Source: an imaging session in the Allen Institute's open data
# The somatostatin cells that work between the pictures

Somatostatin (Sst) interneurons in visual cortex are usually described as followers: a stimulus excites the local pyramidal cells, and the Sst cells answer with inhibition. Most of the 55 cells recorded in this mouse behaved that way. Ten did the reverse. They were active when the screen was blank and fell when a picture appeared, and most kept climbing when an expected picture failed to come.

The division reached beyond the task. When a film was played, those ten were mostly silent, but three came on strongly in one six-second passage, the same passage in which most of the others shut down. Sst activity here ran in two shifts, with one set of cells rising as the other stopped.

## The circuit and the experiment

From other work, Sst cells mainly inhibit the dendrites of pyramidal cells. The excitatory synapses they receive strengthen during sustained firing, which makes their inhibition arrive late (J Neurosci 2023, PMC10601374). They and a second interneuron class, the VIP cells, inhibit each other and have complementary preferences for contrast (Millman et al., eLife 2020). With familiar pictures, VIP cells are the class known for being suppressed by each flash and ramping up when one is skipped (Garrett et al., eLife 2020).

The mouse was a 172-day-old male expressing the calcium indicator GCaMP6f in Sst-lineage cells. Forty-four cells lay in primary visual cortex (V1), at nominal depths of 75, 150, 230 and 300 µm. Eleven lay in the neighbouring lateromedial area (LM), at 230 and 290 µm. Each was imaged about 11 times a second.

For an hour, natural pictures flashed for a quarter of a second, separated by half a second of grey. One picture repeated until it changed to another, and a prompt lick at the change earned water. Occasionally a flash was skipped. The mouse had seen these eight pictures in 43 earlier sessions, but skipped flashes in only one. Five minutes of grey screen came before and after the task, followed by ten showings of a 30-second film. The mouse was moving for 96% of the task, at 12 cm/s on average, so this is a portrait of running cortex.

Activity is given in noise units, multiples of each cell's own measurement noise. A silent cell reads about 0.5.

## One cell in five prefers the gap

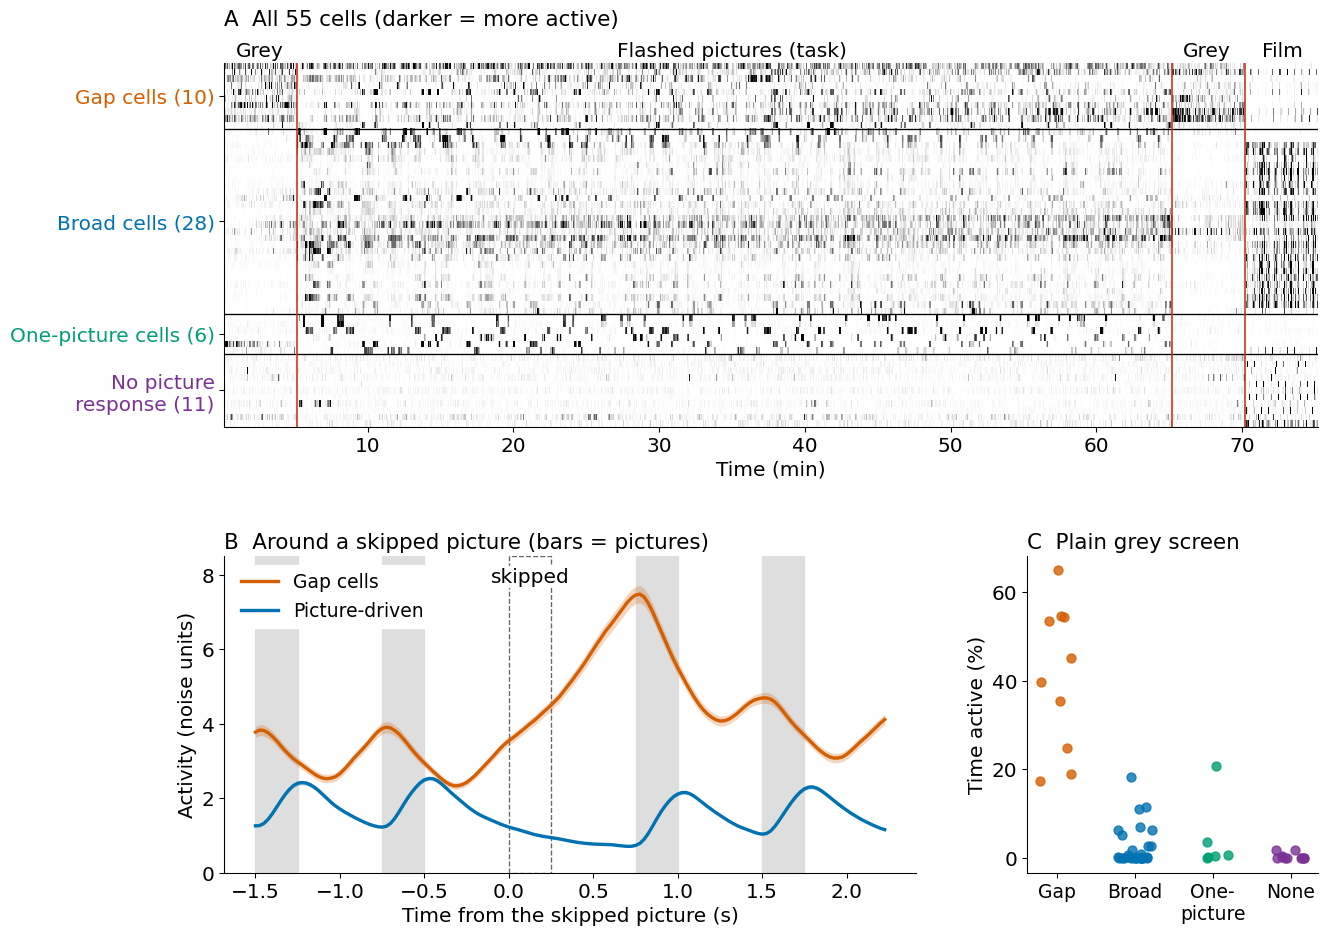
Thirty-four cells (62%) were driven by pictures. Their calcium was halfway up 0.14 s after a picture appeared and peaked at about 0.28 s. Six of them answered a single picture, and I call the other 28 broad cells. Eleven cells (20%) had no appreciable picture response.

The remaining ten (18%), the gap cells, ran in opposite phase. Their calcium began to fall as a picture appeared, reached bottom about 0.2 s after it vanished, and rose until the next one. Nine of the ten fell with all eight pictures. Every one of the 55 cells landed in the same group in the first and second halves of the hour. Gap cells occurred at all four V1 depths, six of them in the 75 µm plane. None was found in LM, although with only eleven cells there that could be chance.

Gap cells needed no flashing rhythm to be active. On the plain grey screen the median gap cell was clearly active 42% of the time, against a median of 0.2% for the other cells (panel C). They were already busy before the day's first picture. The simplest reading is that these cells are active by default in a running mouse, and that patterned input switches them off, either by inhibiting them or by removing their excitation.

## A skipped picture lets the climb continue

When a flash was skipped, the picture-driven cells as a group sank towards rest, while the gap cells as a group kept rising until the next real picture cut them off (panel B). By then their activity was 2.1 times its level at the end of an ordinary gap. The group rose on 184 of 186 skips, and eight of the ten cells did so individually. The rise was about fifteen times larger in the cell bodies than in the surrounding tissue. It was similar whether the mouse slowed or sped up, and it occurred without licking.

This resembles a signal that a prediction has failed, but the timing favours a plainer account. The climb began before the picture was due, and showed no jump at the due moment. Activity rose by 4.5 noise units per second just before it and by 3.8 just after, steepening to about 6 only later. The cells seem to be recovering from the previous picture and, for once, not being interrupted. Electrical recordings in the same task likewise found ramps that pass unbroken through the skip (Sci Adv 2025, PMC12094227). Such ramps occur even in untrained mice, and in some Sst cells as well as their VIP antagonists (Sci Adv 2026, PMC13496207).

The smooth average hides a range of cells. Four levelled off or fell before the next picture, while three gathered speed and supplied three-quarters of the rise. One of those three barely stirred in most ordinary gaps, then surged tenfold, mostly from a quarter of a second after the due moment. They could be error detectors or simply the slowest cells to recover.

The extra activity during a skip also grew, from 1.9 noise units in the first ten minutes to 4.7 near the end, when it overshot the cells' average grey-screen level by about 70%. Three cells carried most of this growth and two went the other way. Their activity on plain grey changed in step (rank correlation 0.78 across the ten), which points to a slow drift in excitability or focus rather than anything specific to skips.

## Both shifts distinguish the pictures

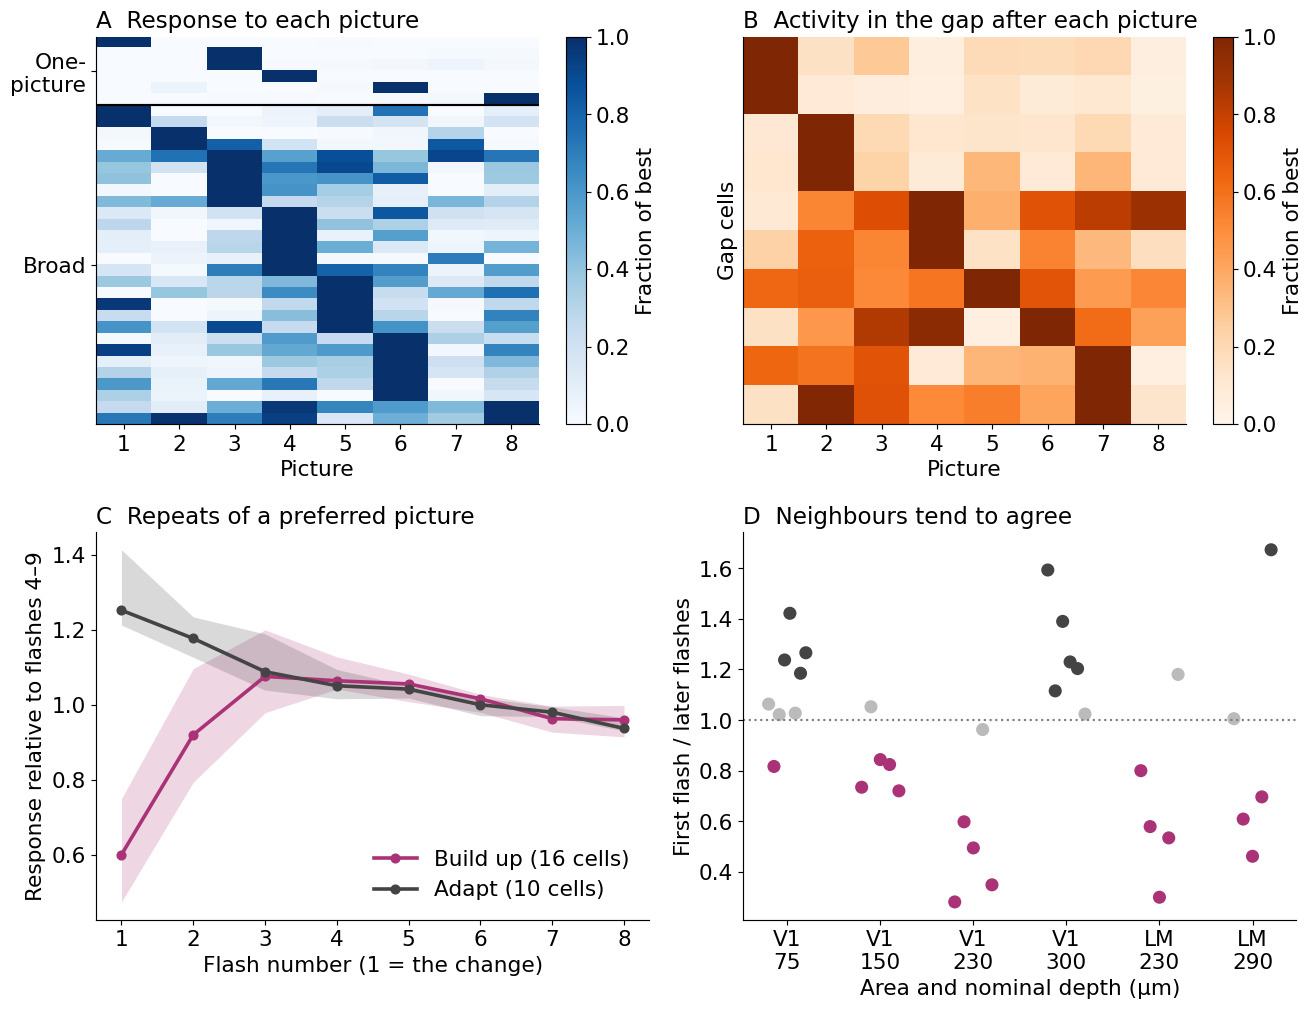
Cells that pool their neighbours indiscriminately should respond to most natural scenes. These did not. Even the typical broad cell gave more than half its best response to only two of the eight pictures (panel A). Together, the 34 driven cells identified the picture on 99% of held-out flashes, where guessing gives 12.5%.

The six one-picture cells were extreme. Their second-best picture evoked at most 5% of the best response, yet they answered their own picture on 70–99% of its flashes. Five lay in the 75 µm plane, and those five also remained practically silent throughout the film. Such cells may be dominated by a few similarly tuned inputs, or need strong drive to cross threshold. Calcium imaging misses weak firing, so it probably exaggerates their sharpness.

More surprisingly, the gap cells were selective too, although they were active when the screen was the same grey every time. The median gap cell reached about 10 noise units after its best picture and stayed near silence after its worst, and different cells favoured different pictures (panel B). The rise within the gap alone identified the preceding picture on 41% of held-out flashes, against 11% with the picture labels shuffled. One flash was enough. In the first gap after a change, the gap cells pointed to the new picture 46% of the time and to the old one only 5%.

The blank interval therefore contains a trace of what was just seen. It need not be a memory that the mouse uses. Picture-specific suppression followed by rebound, or a response to the picture's disappearance, would leave the same trace. Two gap cells reached five and nine times their grey-screen level after their best picture, far more than recovery alone would give.

## Many cells respond least when the picture has just changed

Sensory responses commonly shrink with repetition. Here the opposite was about as common (panel C). In 16 of the 34 driven cells, the first flash of a preferred picture evoked a median of only 60% of the response to later repeats. These cells reached full strength by the third flash, 1.5 s later. Ten cells adapted in the ordinary way, starting at 125%, and eight did neither. Calcium left over from one flash blurs the next, and if it lingers longer than these counts assume, the split becomes even, at 14 cells each. Nine cells still built up under the least favourable assumption.

The build-up was fragile. After a single skipped flash, these cells' response to the same picture dropped to 75%, whereas the adapting cells held at 106%. Cells kept their habits before and after the mouse stopped working for water (rank correlation 0.93). The weak first response also persisted, at 70%, on changes where the mouse did not slow down.

Neighbours tended to agree (panel D). Fifteen of the 20 driven cells in LM and the 150 and 230 µm V1 planes built up. In the 75 and 300 µm planes, nine of 14 adapted and only one built up. With one field of view per depth, this could reflect local patches as easily as layers.

Both strengthening and weakening forms of adaptation are known among V1 interneurons (Nat Commun 2022, PMC8873261), and Sst activity builds over seconds when a grating is familiar (J Neurosci 2021, PMC8287992). Facilitating input synapses are one possible cause. Another is inhibition from VIP cells, whose ramp during a skip would be well timed to weaken the next response. Either way, some pyramidal dendrites may be briefly less inhibited just after the sequence is broken.

## The film brings a partial handover

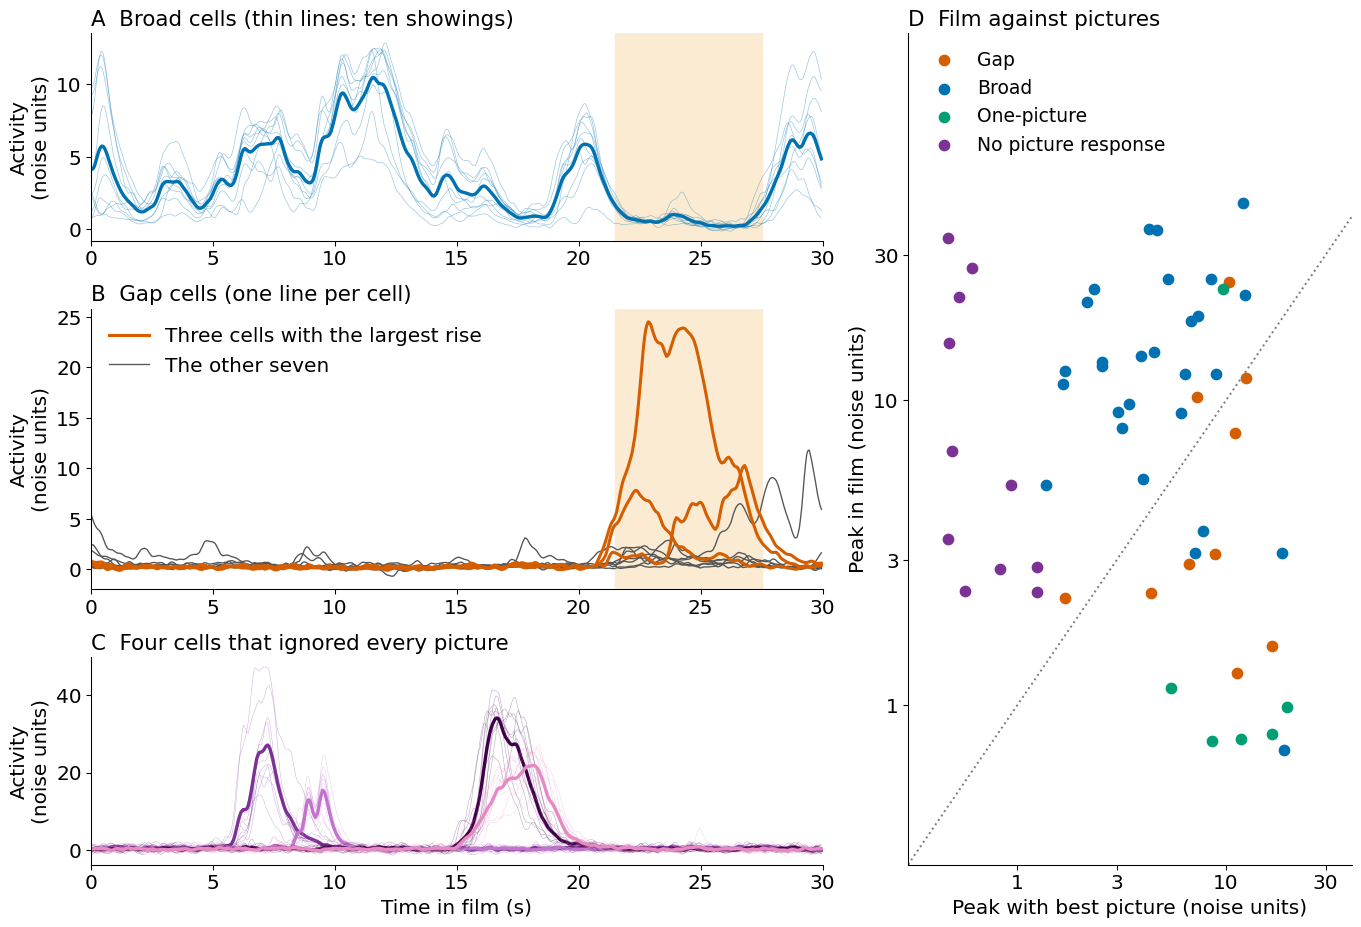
The well-learned pictures were far from the best stimulus for the broad cells. Twenty-four of the 28 peaked higher in the film than with their best picture, and the median ratio was threefold (panel D). Running roughly doubled their activity at a given moment of the film, in line with its known boost to Sst responses to large stimuli (Dipoppa et al., Neuron 2018), and the mouse ran fastest in the scene that drove them hardest. Yet at matched speeds, their average activity was still 2.4 times higher in the film than in the task. Continuous, moving input should suit cells with facilitating synapses, though longer stimulation also lets more calcium accumulate, and the film was less familiar.

From about 21.5 to 27.5 s into the film, the broad cells fell from an average of 4.2 noise units to 0.65, nearly silence. In that passage the gap cells' average rose from 0.6 to 3.2 (panels A and B). The exchange occurred on all ten showings, although the groups had been defined by the flashed pictures alone. It held whether the mouse was running (from 0.6 to 3.7) or still (from 0.7 to 2.4), and its gaze barely moved. But one gap cell supplied more than half of the rise, and three supplied over 80%. The other seven rose only from 0.5 to 1.1, a quarter of their level on the preceding grey screen.

So some gap cells can be active with a scene on the screen. My guess is that this passage offers little contrast or motion in the part of the visual field these cells serve, making it more like grey. The film frames were not available to check. Silence of the broad cells was not sufficient, however. They also dipped for about a second near 18 s, and the gap cells did not take over.

## Some silent cells were waiting for one scene

Four of the eleven cells that ignored the pictures gave some of the cleanest responses of the day (panel C). Over the preceding 70 minutes, three of them had produced no clear calcium transient and the fourth had produced two. In the film, each burst to 16–34 noise units during a single passage lasting 1 to 2.6 s, on at least nine of the ten showings.

Two more of the eleven followed the film less strongly. That leaves five cells, 9% of the sample, with occasional transients and only weak or erratic ties to anything shown. Eight pictures are evidently too narrow a test for calling an Sst cell unresponsive. The four film cells probably require a particular feature or motion that no still picture supplied. Cells that never became active would tend to go undetected, so the truly silent fraction may be larger.

## The shifts do not fluctuate in opposition

If the gap cells were one assembly driven by arousal, they should rise and fall together on the grey screen. They hardly did. Running, pupil size and brain movement together explained only about 7% of a typical gap cell's fluctuations. Apart from these, the average correlation between two gap cells was 0.03.

Particular pairs were nevertheless related, with correlations from −0.22 to 0.35. Pairs that fluctuated together on grey also varied together from flash to flash in the task (rank correlation 0.55 among gap cells and 0.29 among all 44 responsive cells, both beyond shuffled values). Spontaneous and evoked activity thus seem to share background inputs. Liking the same pictures did not clearly predict the spontaneous coupling (0.03 among all 44, an uncertain 0.25 among gap cells), but most driven cells were too quiet on grey for a strong test.

Gap cells and broad cells were not anticorrelated, either on grey (0.01) or, more tellingly, in their flash-to-flash variation (0.00). This counts against a seesaw in which one group directly silences the other. More probably the stimulus acts on the two groups by separate routes.

## The mouse quit, but the cells did not

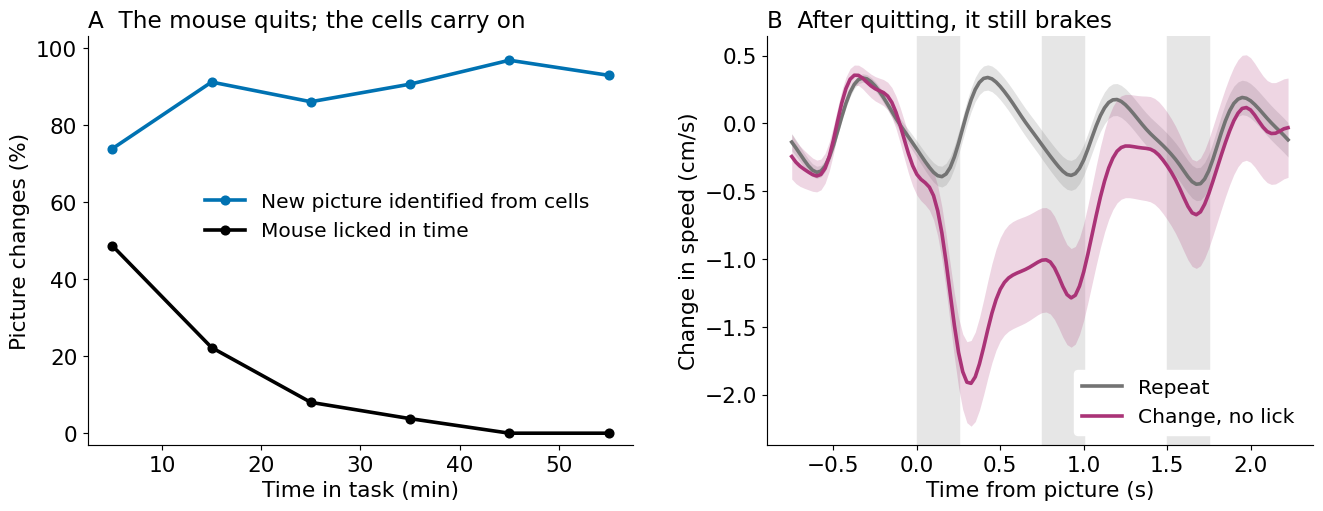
The mouse performed poorly. It caught 49% of changes in the first ten minutes and 22% in the next ten. It earned its last reward at 35 minutes and then missed all 148 remaining changes, while running faster and with a wider pupil than before. It had not become drowsy, and it still registered the changes. After an unanswered change in this late period it slowed by 1.3 ± 0.3 cm/s over most of the following second, and after a repeat by 0.0 ± 0.1 (panel B).

The driven cells identified the new picture from its first flash on 86% of changes before the mouse quit and 93% afterwards (panel A), or about 98% in both periods once calcium left by the old picture was discounted. While it was still working, activity just before or just after a change did not reliably separate the 34 hits from the 121 misses, although so few hits could hide a small effect.

In the half second before 118 premature licks, the mouse was already braking by 3.3 cm/s and the gap cells were about 7% less active than usual. That dip vanished in comparison with moments of equal speed. Eleven individual cells still differed, in both directions, but three were cells with no picture response, so small movements of the brain may contribute. There was no convincing sign of a decision in these cells. The failure to lick more likely arose in circuits for motivation or action.

## What one mouse can show

This session shows a stable division among Sst-labelled cells that carried across grey screen, flashed pictures and, less completely, film. It does not show that the groups are molecular types. Gap cells might be a subtype of their own, or ordinary Sst cells whose position in the visual map leaves them suppressed by these particular stimuli. This mouse line also labels some fast-spiking parvalbumin cells, about 6–10% of labelled neurons in most areas and fewer in upper V1 (Hu et al., Front Neural Circuits 2013). The plane recorded as 75 µm held 19 cells, unexpectedly many for so shallow a depth, so I assign no cell to a layer.

If the gap cells do inhibit dendrites as other Sst cells do, then Sst inhibition does not simply switch off between stimuli. It passes to different cells, in a pattern that depends on what was last seen. An average over all Sst cells would hide most of that exchange.

